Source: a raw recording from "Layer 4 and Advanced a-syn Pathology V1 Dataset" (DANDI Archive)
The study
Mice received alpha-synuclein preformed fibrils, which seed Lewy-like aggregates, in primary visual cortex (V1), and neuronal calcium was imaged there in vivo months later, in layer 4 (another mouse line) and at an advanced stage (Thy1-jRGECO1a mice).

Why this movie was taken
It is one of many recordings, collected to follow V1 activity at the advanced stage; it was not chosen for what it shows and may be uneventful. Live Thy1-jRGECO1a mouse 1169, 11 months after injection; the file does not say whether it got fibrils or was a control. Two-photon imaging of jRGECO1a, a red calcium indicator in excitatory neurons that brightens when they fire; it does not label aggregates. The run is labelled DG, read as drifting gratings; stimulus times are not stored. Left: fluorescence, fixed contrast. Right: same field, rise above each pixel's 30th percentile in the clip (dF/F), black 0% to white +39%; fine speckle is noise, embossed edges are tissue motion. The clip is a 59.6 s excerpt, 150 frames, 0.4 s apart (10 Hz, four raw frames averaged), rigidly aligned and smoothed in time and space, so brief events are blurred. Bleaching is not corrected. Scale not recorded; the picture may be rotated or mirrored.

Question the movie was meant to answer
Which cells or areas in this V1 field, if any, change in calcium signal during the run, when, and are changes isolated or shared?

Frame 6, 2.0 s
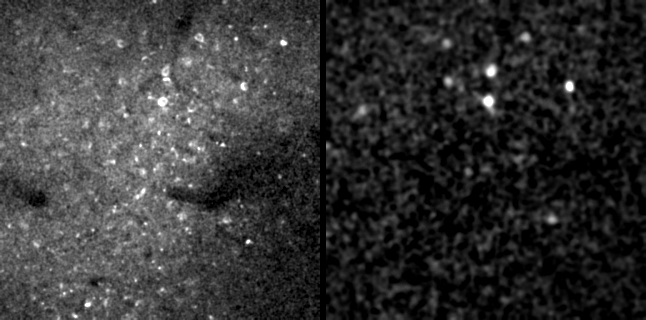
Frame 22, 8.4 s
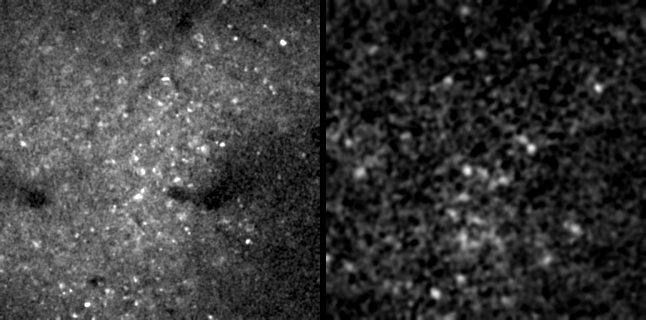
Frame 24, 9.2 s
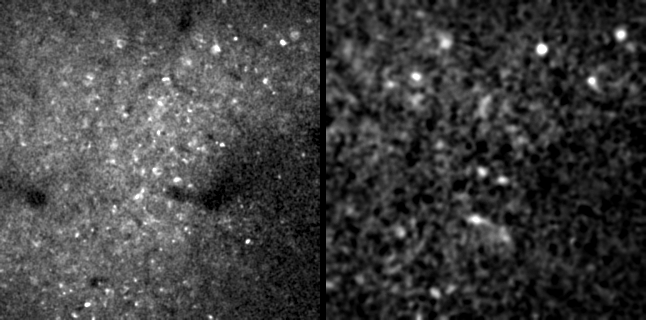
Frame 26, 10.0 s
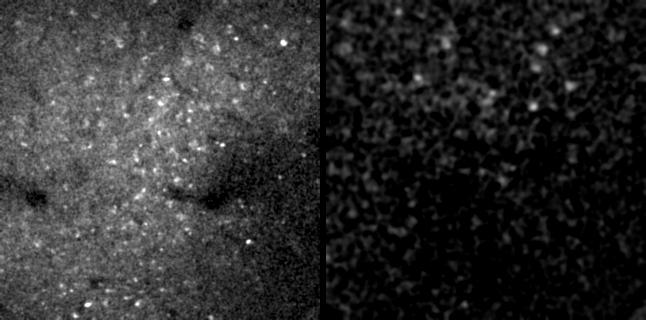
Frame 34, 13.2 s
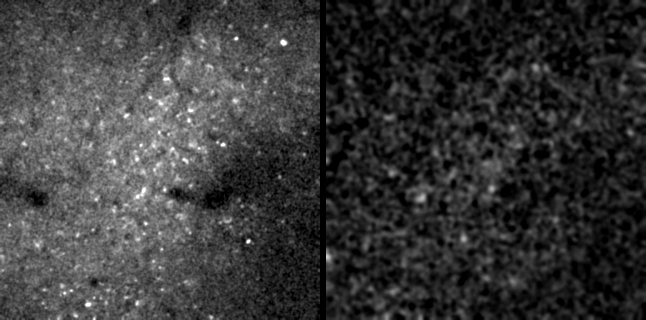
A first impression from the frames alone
Several unrelated neurons repeat parts of their firing pattern about 32 s later, i.e. eight beats of 4 s. Frames and notes: the crescent cell's bouts near 2, 10 and 14 s recur near 34, 42 and 46 s. The ring-shaped soma's bouts near 6, 17.6 and 21.6 s are followed by bouts near 38, 49.6 and 52 to 53 s, and its site is raised in the 6.8, 18.4, 22.0, 49.6 and 52.4 s frames. The lower pair member is active near 7 and 18.8 s and again near 38.8 and 50.6 s. Established: grating protocols often cycle through a fixed set of directions. Inference: if one stimulus lasts one beat, eight in a fixed order would give this repeat, and a hidden stimulus sequence might be recoverable from the calcium alone. Not every event repeats: the crescent cell fires near 26 s with no reported bout near 58 s and near 54 s with none near 22 s, and the upper-edge cell active near 7 and 52 s does not follow the rule. The match was found afterwards in under two cycles, so it could be chance.

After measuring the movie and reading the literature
Visual neurons repeat a 32-second pattern
In two grating recordings from one mouse, many neurons partly repeat their firing 32 s later on a 4 s beat, as expected if eight moving gratings were shown over and over in one fixed order, though the stimulus log that would prove it is missing.

The test that would settle this, comparison with a stimulus log, cannot be run, and the unstimulated control is imperfect. What follows is therefore an inference from timing.

Neurons in visual cortex prefer particular directions of motion, so an unchanging loop of gratings should make each tuned cell repeat its pattern once per loop. The first reader suspected a 32 s loop from three cells. Their bout times are right in 3 of 3, but they were favourable picks, ranking 1, 7 and 8 of 103 at 32 s, and one correlates equally at 28 s. The other pair member and the upper-edge cell do not repeat.

Across this field, 66 of 103 cells are positive at 32 s, and 32 s is the top lag, also in image blocks with no cell selection. Twenty of 146 strong events recur after 32 s, three times the typical lag. The effect is modest: 20 s is nearly as strong and one shuffle gives p=0.14.

The same mouse's other grating run, in a different field, is clearer: 64 of 76 cells are positive and 62% of windows find their best match 32 s away (chance 2.6%). Its 12 and 20 s peaks are symmetric, as a 32 s loop requires. Mouse 1163 has the 4 s beat and a weaker repeat. Mice 1218 and 1229 have neither by lag covariance, although their few recurring strong events do peak at 32.0 s (11 of 149; 8 of 81).

Against the reading, the unstimulated run of the original field shows a broad 31-33 s bump as large as the main clip's, passes the shuffle and has as many cells whose best lag is 32 s. It lacks the 4 s beat, its strong events recur only at the background rate (7 of 135), and its bump fades in unselected blocks. One-minute clips can clearly produce chance repeats.

Seen: a 4 s beat and 32 s repeat in this mouse's two grating runs. Untested: that gratings cause it, that there are eight, and their directions. A 135-degree step fits 2 of 5 grating runs (ranks 1 and 34 of 2,520) and not the other three. Frame averaging and excerpting cannot create a 32 s lag, though the short excerpt limits the evidence; screen light may add to the shared beat.

The nearest paper opened used eight 4 s gratings in fixed sequential order, so the phenomenon is ordinary. No source paper was found (a check and searches). It says nothing about synuclein; its use is practical, for recovering a missing protocol.

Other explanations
1. Chance match picked afterwards (about 8%). For: the main clip alone is moderate evidence, and the unstimulated run shows a 32 s bump on several measures. Against: that bump is broad, without a 4 s comb, and drops to rank 21 of 80 in unselected blocks and rank 25 of 81 in events; named cells do not share it (0.19, 0.07, -0.32); 16238546 repeats independently.
2. Slow network, arousal or breathing cycle (about 4%). For: the unstimulated bump and shared brightness swings. Against: the sharp 4 s beat is confined to grating runs; cells peak at different phases (concentration 0.32); shared signal removed.
3. Screen light or motion (about 3%). For: the 4 s modulation in the darkest 3% of pixels is 1.5% of mean, versus 2.6% in bright tissue, so some shared light or haze is possible. Against: local background subtracted; named cells rise 40-60% at different times.
4. Processing. Averaging four frames, 1-2-1 smoothing and the excerpt cannot create a 32 s lag; the high-pass I added shapes the lag curve. White noise through my high-pass and shared-mode removal gives excess 0.001, SD 0.022, maximum 0.067 in 300 runs, against 0.074 observed; white noise is an easy null. Raw traces also peak at 32 s.
5. Another loop length, e.g. 20 s. The 20 s peak is strong in the main clip, but 32 s is ahead in 16238546, where 12 and 20 s are symmetric.
6. Fibril pathology: untestable, injection status unknown.

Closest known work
PMC9789112 (opened, passages) is nearest: two-photon V1 imaging, 4 s drifting gratings, eight directions in sequential order, 5-10 trials each. Same: fixed order of eight and evoked transients. Differs: 10 s grey gaps, 45-degree steps, GCaMP6f, Shank3 mice, known protocol. Left as new: only that the loop can be inferred from these files without a log.
PMC6181368 (opened, passages): Thy1-jRGECO1a mice, eight directions, tuned V1 responses over 5 trials; no synuclein, no recovery of order.
PMC6448874 (opened, passages): eight directions in pseudo-random order, so a fixed loop is not universal.
PMC9629826 (opened, passages): static gratings in random order.
PMC8643497 (opened, passages): cortical dysfunction after fibril seeding; no grating passage found.
PMC11507930 (opened): cortical synuclein inclusions; no match for V1 or gratings.

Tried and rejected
Beat shuffle as sole proof: rejected, since the unstimulated run passes it (p=0.0006). Raw shuffle at lag 8: significant only in 16238546 (p=0.0007); main p=0.14, 1163 p=0.45. After high-pass: 1163 p=0.0002, 1218 p=0.16, 1229 p=0.18. Per-cell best-lag and clear-peak counts do not separate grating from unstimulated runs. Best-match windows at 32 s: 26% main, 62% 16238546, 40% 1163, but also 20% unstimulated and 12% 1229, 0.8% 1218. In 1163 the 32 s excess ranks 4 of 80, peaking at 32.8 s. Stimulus locked to recording start: mean 4 s phases 1.01, 0.06, 2.39 s, no agreement. Same cells across grating runs: different fields. Repeated frames: none. The comb calculation that crashed in a check was redone in a check: peaks above troughs at every multiple of 4 s in three grating runs (main, 16238546, 1163), not in 1218, 1229 or the unstimulated run.

